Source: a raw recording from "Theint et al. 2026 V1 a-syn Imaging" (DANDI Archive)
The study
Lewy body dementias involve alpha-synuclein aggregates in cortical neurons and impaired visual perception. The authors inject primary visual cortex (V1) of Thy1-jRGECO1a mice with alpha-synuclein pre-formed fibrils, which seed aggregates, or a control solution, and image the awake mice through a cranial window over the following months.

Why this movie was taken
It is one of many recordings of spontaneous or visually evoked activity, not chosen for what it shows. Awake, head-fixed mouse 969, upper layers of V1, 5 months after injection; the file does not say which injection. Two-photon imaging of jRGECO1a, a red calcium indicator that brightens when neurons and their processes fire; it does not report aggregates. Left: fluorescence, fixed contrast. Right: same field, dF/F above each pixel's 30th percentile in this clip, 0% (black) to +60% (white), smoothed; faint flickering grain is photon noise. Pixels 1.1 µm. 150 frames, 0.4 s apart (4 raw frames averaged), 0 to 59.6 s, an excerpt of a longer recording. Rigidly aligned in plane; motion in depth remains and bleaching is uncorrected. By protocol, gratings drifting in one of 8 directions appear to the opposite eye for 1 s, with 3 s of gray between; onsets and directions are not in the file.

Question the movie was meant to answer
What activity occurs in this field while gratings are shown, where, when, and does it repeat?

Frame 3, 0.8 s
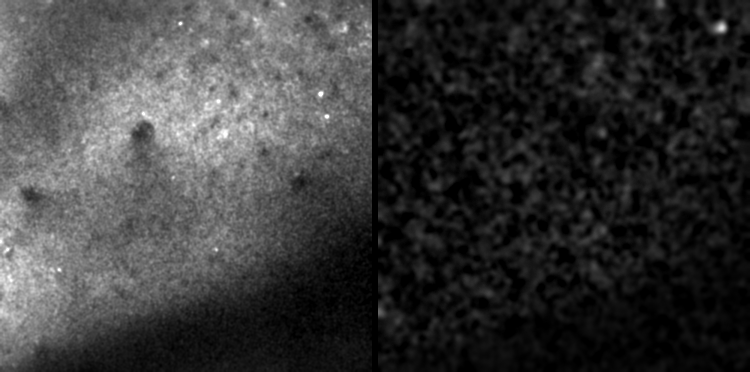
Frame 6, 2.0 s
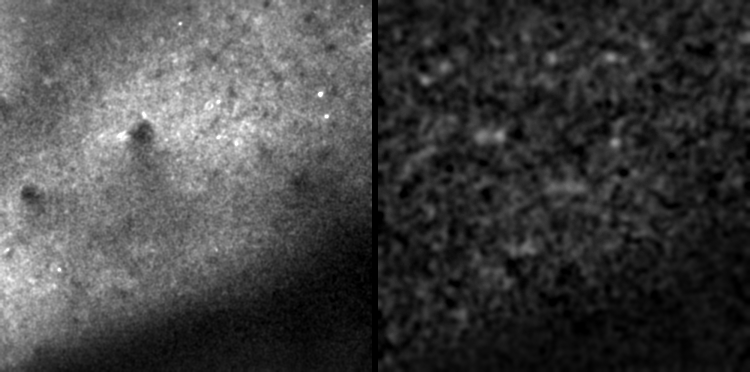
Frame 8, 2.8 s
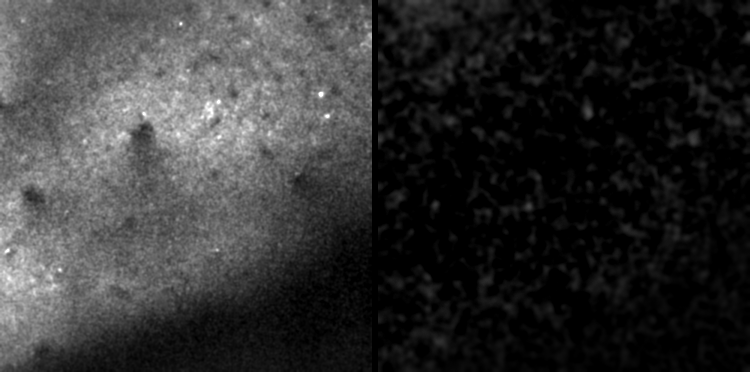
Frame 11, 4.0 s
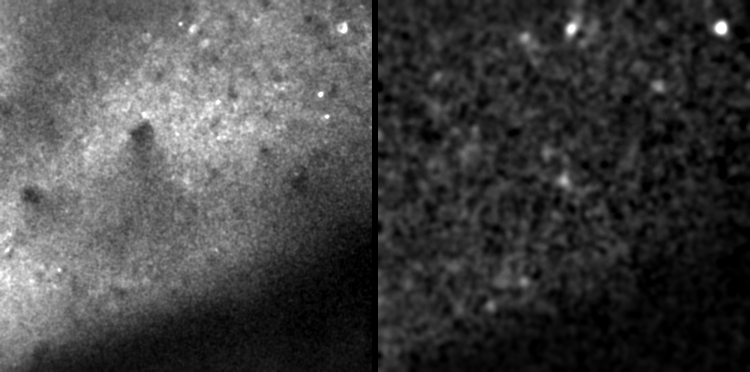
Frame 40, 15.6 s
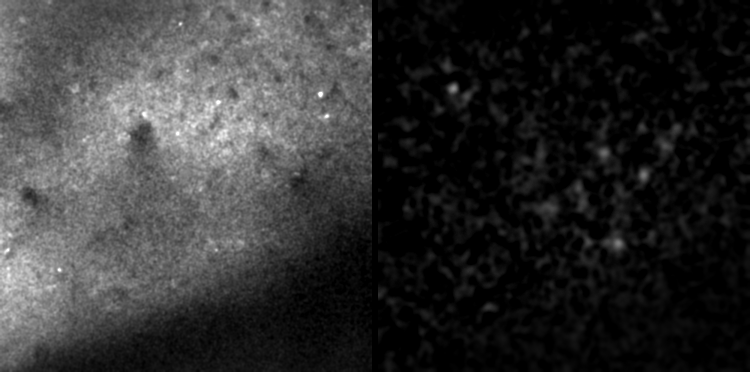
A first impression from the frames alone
The 'off-beat' cells seem to share a part of the cycle: the late gray interval, not random times. Seen or noted: taking 1.6 s as beat zero with a 4 s cycle, the corner cell fires at about 3.2, 2.0-2.8 and 2.8 s into the cycle; the cell above the gap at about 2.4-3.2 and 2.0-2.8 s; its neighbour at about 2.8, 3.6, 3.2, 2.8, 2.0 and 1.6-2.4 s; the structure beside the bright spots at about 2.0 s both times (23.6 and 47.6 s); the second corner-edge site at about 2.0-2.4 s (23.6 and 44.0 s). Almost none of these bouts starts in the first 1.6 s. The notes called this firing spontaneous because there was no fixed delay, but a broad preference for gray would also give variable delays. Inference: these may be neurons suppressed by the grating or released after it, a class with reduced firing during the shared drive. Caveat: they were chosen partly because they are off the beat, and the summary reports that compact events as a whole are evenly spread.

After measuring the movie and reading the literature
'Off-beat' flashes show no clear gray-screen preference
In one minute of a mouse watching striped patterns, 11 of 13 flashes at five brain spots picked for being out of step fell late in the stimulus cycle, but over all 112 active spots flashes came at every part of the cycle, so a gray-preferring group is not shown.

The decisive test could not be run: the full recording and its stimulus times are not available here. What could be tested came out mostly against a shared preference for late gray. Over 112 sites and 160 bouts, chosen without regard to phase, onsets fall evenly through the 4 s cycle (p = 0.79).

The beat itself is real. The 4 s period is the strongest in four of four grating movies and in neither of two spontaneous ones. Against that beat the reader's timings are mostly right: at five named places 11 of 13 bouts start outside the first 1.6 s. The exceptions are 10.8 and 46.8 s. I could not find the neighbour with six bouts. These places were picked partly for being off the beat, and a three-bout site avoids the first 1.6 s by chance about one time in five.

Individual sites do tend to repeat their own phase, more than shuffled bouts (agreement 0.30, p = 0.001), clearly so in two of three other grating movies and in neither spontaneous movie. That is ordinary stimulus locking and includes on-beat sites. The further step, that gray is a preferred phase, is weak. All-gray sites number 5 of 13 or 6 of 18, neither above uniform or shuffled expectation at p = 0.14. Other versions do reach p = 0.034 (6 of 18) and about 0.01 (7 of 13). Sites whose first two bouts fell in gray stayed there in 7 of 7 or 8 of 9 later bouts, but sites chosen by other windows did as well, 8 of 8 and 10 of 11 for example. A spontaneous movie also gave a nominal excess of all-gray sites.

Suppression during gratings was looked for in the resting signal. Two of five places showed a dip with local-background correction, none with two other treatments. A fixed-delay offset response is not supported here, since phase within gray does not repeat within sites.

The corner and corner-edge sites remain the best candidates, three gray bouts of three each. Each fires in at most 3 of about 15 gray periods, too few to separate gray preference from sparse spontaneous or direction-selective firing. I put a real gray-preferring minority at about 25%.

The class is known in V1: PMC11015011 reports neurons inactivated by gratings, 38% of them tuned to interstimulus periods. The source paper could not be read, the injection is not stated, and nothing here bears on alpha-synuclein. Cause, cell type and behaviour are untested.

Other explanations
1. Gray-preferring or grating-suppressed neurons (about 25%). For: two sites (corner, corner edge) are all-gray with either correction, 3 of 3 bouts each, and within-site phase agreement. Against: gray window not special in the rotation scan; on-beat resting dip depends on correction.
2. Fixed-delay offset neurons (under 5%). Against: exact phase within gray is not consistent within sites here (p = 0.42, 0.19), and bouts start 1.2-3.2 s after beat zero. The same test finds consistent gray phases in mouse 973 (p = 0.000-0.001), so it can detect them.
3. Direction-selective cells or neuropil responding in only some trials. Could give within-site phase agreement; untestable without direction labels.
4. Shared spontaneous or arousal events (about 5%). 4.0 and 23.6 s fit; overall sharing p = 0.15. No behaviour record.
5. Background correction pushing events into gray: a contributor. No locked uncorrected tile peaks 1.2-2.4 s after the field peak, while corrected tiles form a cluster there. It cannot make 20-56% bouts from a field swing of about 4%.
6. Noise, saturation, motion in depth: 147 positive and 0 negative events, 0.05% saturated pixels. Unlikely for large bouts; small ones less sure.

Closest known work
Nearest, opened at passages found: PMC11015011, layer 2/3 V1 of awake mice viewing drifting gratings in eight directions. Some neurons ('offsembles') are inactivated by gratings, 38 ± 5% of them tuned to interstimulus periods. Same: area, method, stimulus type, proposed class. Differs: 12 mice, known stimulus times, no fibril study. Nothing is left as new beyond an unproven example.
PMC8643497, opened at passages found: more spontaneous activity in somatosensory cortex after fibrils; the passages do not concern gray phase.
PMC7092962, search abstract only: about half of mouse V1 neurons respond to gratings in typical studies, fewer in superficial layer 2, so many off-beat cells are expected.

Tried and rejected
First-harmonic tile phases: 905 of 1700 uncorrected tiles are locked, nearly all at or just before the field peak; 60 of 1700 with local-background correction, some around 2 s, which division by the background can produce.
Split halves without merging close bouts: 0.78 of held-out bouts in gray for off-beat-selected sites against 0.62 for others; superseded by checks.
Leave-one-out, 0.90-0.92 in gray: inflated, since all-gray sites are counted repeatedly.
First two bouts in gray, then later ones, other movies (additive, then regression correction): 969 at 4 months 7/10, 6/7; 973 11/12, 8/8; 649 18/26, 11/15; spontaneous 12/19 and 17/28, then 4/6 and 11/15. Higher in 973, but there nearly every window does as well.
Resting-signal comparison: small on-beat dips vanished with other corrections.
Tracking cells from 4 to 5 months: best correlation 0.13, against 0.98 for a true match.
Not runnable: full 1500-frame recording, stimulus log, changed gray duration.
Raw-data handling: the clip uses 600 of 1500 raw frames, so two to four bouts per site; averaging four frames blurs onset to 0.4 s; per-pixel percentile baselines and smoothing affect which small bouts pass. Excerpting can make such small-number clustering; these steps cannot create the largest bouts.

